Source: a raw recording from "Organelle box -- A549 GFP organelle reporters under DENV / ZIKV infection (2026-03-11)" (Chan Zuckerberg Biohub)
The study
Live A549 human lung adenocarcinoma cells, each well carrying one GFP-tagged organelle marker, were imaged in 3D every 6 h on a spinning-disk confocal, in two uninfected replicate wells and in wells given Dengue or Zika virus. The collection allows organelles and cell shape to be compared across these conditions.

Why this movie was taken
It is one field of the Zika well D2, one of 9 Zika fields with this marker; nobody chose it for what it shows. Left: GFP-tagged LAMP1, a lysosome marker, as a maximum projection that may not span the cells' whole depth, shown with gamma 0.7 and fixed contrast; the brightest parts can saturate. Right: label-free phase, one plane, reconstructed from brightfield. Four frames, at 0, 6, 12 and 18 h after the first; filming began a few hours after virus was added, exact delay and dose not given. Scale 0.353 µm per pixel. No channel reports which cells are infected. Cells can move, divide or detach unseen between frames. Bleaching, drift and focus are not corrected. Fields of one well may overlap and are not independent replicates.

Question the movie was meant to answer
Do the LAMP1 signal and the cells' shape, number or arrangement change over 18 h in a Zika-exposed well, and if so how, compared with uninfected and Dengue fields?

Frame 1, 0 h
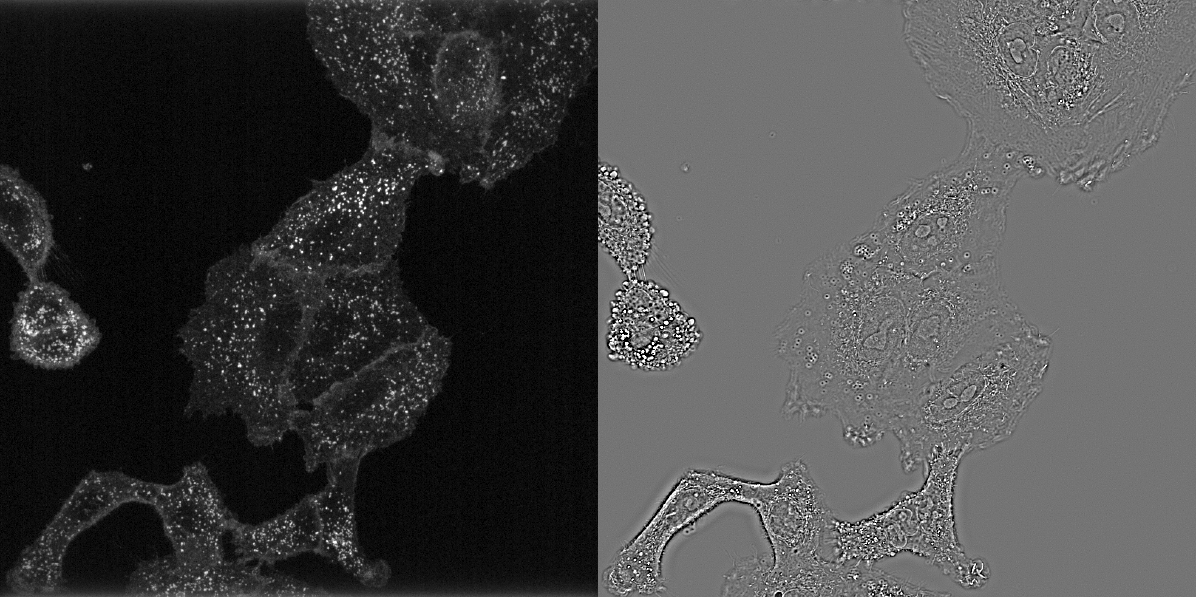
These A549 lung epithelial cells carry LAMP1-GFP in the membranes of their lysosomes and late endosomes, the acidic compartments that receive endocytosed and autophagic cargo and degrade it. In other work, Zika virus enters by endocytosis, fuses from acidified late endosomes (PMC6500006) and replicates on remodelled ER, so infection could alter lysosome number, size or position, and later the cell's shape and attachment. This well tests for such changes, but nothing here identifies infected cells.

At this first time point, a few hours after exposure, most cells are well spread and joined in an island, with flat margins and clear nuclei and nucleoli in phase. Their lysosomes are mostly discrete puncta dispersed through the cytoplasm and sparser over several nuclei. One cell in the island's narrow middle holds larger, brighter puncta concentrated to one side of its nucleus, so lysosomes already vary between neighbours. Faint LAMP1 also traces cell margins and contacts, consistent with a plasma membrane pool, probably enhanced where membranes overlap or stand upright.

Cells below the island are narrower, with long processes. Two compact bodies stand apart, joined to each other by a thin bridge. Refractile lobes ring both, and LAMP1 gives the rounder one a scalloped edge, so many are probably surface blebs rather than internal granules. A faint LAMP1 line crosses the rounder body, which may already be two apposed cells. Uninfected wells hold similar blebbed cells, so this appearance does not indicate infection.

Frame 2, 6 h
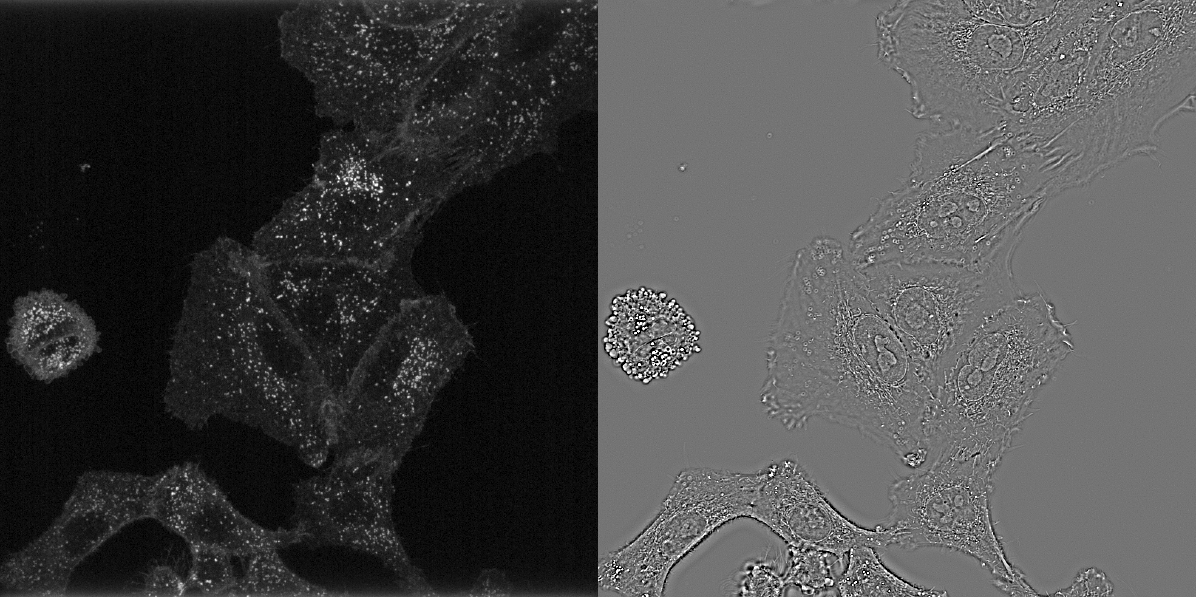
Several island cells now hold their lysosomes close to the nucleus. The cell at the island's lower right has gathered its puncta into a tight one-sided cluster, their median distance from the nucleus falling from about 6 to 4 µm, and the narrow-middle cell has a tight cluster too. In the left-hand cell the puncta stay about 8 µm from the nucleus while the lamella broadens past them, so spreading more than inward transport leaves that lamella sparse. Greater net dynein-driven transport along microtubules is a plausible cause in the clustered cells. In other work, starvation or altered cholesterol shifts this balance (PMC5691037), so clustering cannot be assigned to Zika.

The cells are also migrating and reshaping: island margins and contacts have moved, while several lower cells are broader. Most remain attached with clear nuclei, showing no general loss of adhesion. Below them, two small rounded cells have appeared side by side, covered in blebs. They may be daughters finishing division, which often bleb, though stressed cells would look similar.

The compact isolated body persists, but its partner is no longer in view, having moved or detached. The body's LAMP1 line is clearer, with a dark area and puncta on either side, favouring two apposed cells, though a folded or double nucleus would look similar.

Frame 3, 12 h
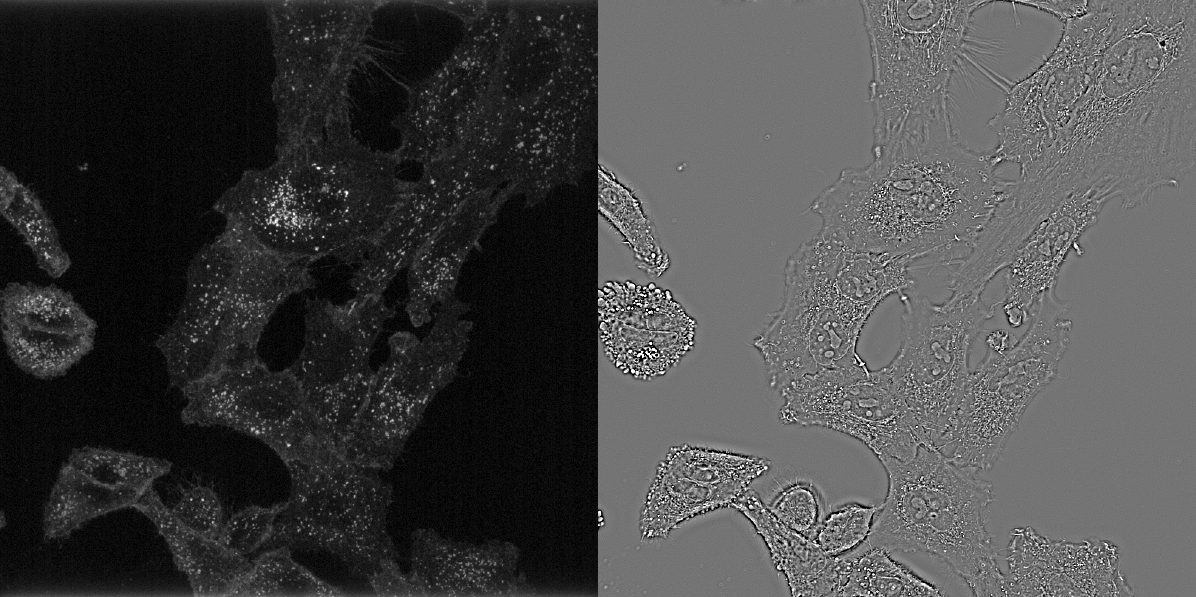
The cells are multiplying as the island loosens. Below the middle cell, three large nuclei at 6 h have become six smaller ones, about 280-370 µm² then and 120-225 µm² now. Roughly equal total nuclear area makes division of all three the likeliest account, though no mitosis was caught and immigration cannot be excluded. Gaps have opened between neighbours, and fine strands, probably retraction fibres, stay anchored across the upper gap. Rounding to divide, migration and contractile pulling could each break contacts faster than they renew. Most cells remain spread with clear nuclei.

Lysosomes follow each cell's state. The middle cell, probably the same one, keeps its dense juxtanuclear cluster. Puncta in the cell now at the lower right still lie mainly on one side of its nucleus, so they have not clearly dispersed. In stretched cells, puncta form rows, probably along microtubules.

Below, a compact wedge holds two adjacent nuclei with a LAMP1 line between them, probably a new pair of daughters where one nucleus lay at 6 h. Two small, smooth-edged cells sit side by side near the earlier blebbing pair, fitting daughters that have stopped blebbing and begun to spread. The isolated compact body's midline is clearer, favouring apposed cells. An elongated cell again lies beside it where its partner had been, so the partner may only have moved away. None of this identifies infection.

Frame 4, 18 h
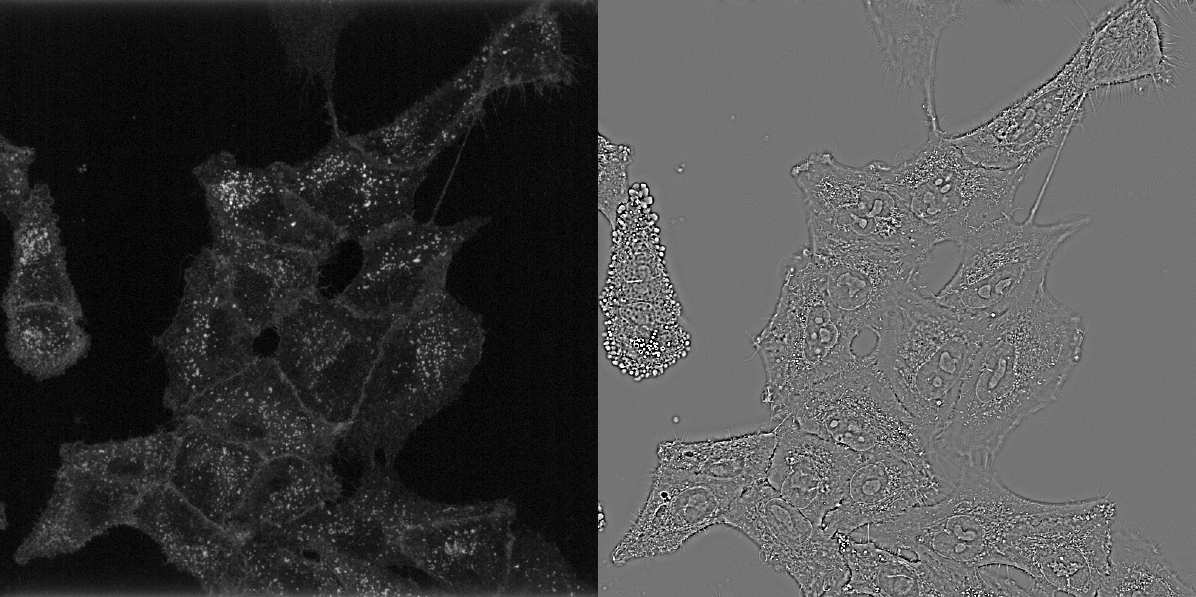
The loosening seen at 12 h was temporary: the cells have regrouped into a more compact sheet. Internal gaps have shrunk, the largest from about 550 to 60 µm², lower cells have joined the island, and LAMP1 now traces long, nearly continuous contacts. Spreading lamellae probably met and re-formed junctions. The upper cells have withdrawn or moved away, leaving thin tethers, so this is redistribution rather than general detachment. The two small lower cells are no longer distinct and two flat cells with round, clear nuclei occupy their place; they probably respread, which favours recent division over lasting damage. The wedge remains a pair, its two nuclei now in broader cells.

Lysosomes remain punctate and vary between cells. The dense juxtanuclear cluster persists at the island's upper left, while the adjacent cell also has large, bright puncta. Both have nuclei smaller than the earlier middle cell's, about 190-220 against 280 µm², so the two could be its daughters, though division was not seen.

The isolated blebbed body has elongated but still has an internal boundary, favouring two apposed cells. There is no field-wide lysosomal collapse or cell loss. Puncta are dimmer than at 0 h, but uninfected fields dim similarly, so this is not a sign of Zika. Which cells are infected remains unknown.

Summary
These A549 cells keep LAMP1-bearing lysosomes and late endosomes as separate compartments, moved along microtubules, while the cells themselves migrate, apparently divide and remake contacts. At 0 h, broad cells hold mostly scattered puncta; a middle cell already has larger, brighter ones. By 6 h, the middle and lower-right cells have tight clusters beside the nucleus, plausibly through a shift toward dynein-driven transport, while the left-hand cell spreads past its lysosomes. At 12 h, the middle cell, probably the same one, and the cell at the lower right still hold one-sided clusters.

The island opens gaps at 12 h, with retraction fibres left across the upper one. In the same interval, three large nuclei below the middle cell give way to six smaller ones of similar total area, and a wedge below comes to hold two. A blebbing pair at 6 h, two small smooth cells at 12 h and two flat cells at 18 h fit one division followed by respreading. No mitosis was caught, so immigration remains possible. By 18 h, the middle and lower cells have regrouped into a sheet with long LAMP1-outlined contacts, while the upper cells have withdrawn, leaving thin tethers. An isolated blebbed body persists nearby.

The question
Partly. Within this field, lysosomes stay punctate but their position shifts cell by cell, cell number appears to rise, and broad cells give way to a more crowded sheet after gaps open. No widespread rounding, detachment or lysosomal collapse is seen. LAMP1 puncta lose about a third of their median contrast over 18 h. Three uninfected fields lose about 21-32% and another Zika field 32%, so bleaching or time in culture explains this better than Zika does. Uninfected cells also show blebbed compact cells, opening gaps, retraction fibres, clustered puncta and LAMP1-outlined contacts. Cells cover more area in all these fields: from 43 to 54% here and from 34-51 to 60-72% in the uninfected ones, too few fields to call a difference. The one Dengue field examined is denser with brighter clusters, but already at its first frame, so well or expression differences could account for it. No Zika-specific change is evident, though infected cells are unmarked. In other work, Zika-infected A549 cells at a multiplicity of 1 began to round only about 24 h after infection, later at lower doses (PMC9431523), so this movie may end too early.

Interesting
1. The middle cell's lysosomes are unusually bright at 0 h and clustered at 6 and 12 h; two neighbouring cells with smaller nuclei have bright puncta at 18 h. A lysosomal state may persist or be inherited. The pattern is clear, the lineage uncertain. Imaging every 10 min with a nuclear marker and an acidity or protease probe would test this.

2. The isolated body keeps its refractile, bleb-like lobes for 18 h and shows an internal LAMP1 line, faint at 0 h and clear from 6 h, probably where two cells meet. Similar cells occur uninfected. It may be stressed yet viable. Moderately sure of two cells, unsure of viability. Membrane, nuclear and death dyes would help, with viral antigen staining afterward.

3. LAMP1 traces contacts, most continuously at 18 h. This could be a surface pool, supplied by lysosome exocytosis or direct trafficking, or simply overlapping membranes. The lines are certain, their cause is not. Surface LAMP1 staining without permeabilization, alongside E-cadherin and an independent membrane marker in single optical planes, would separate these.

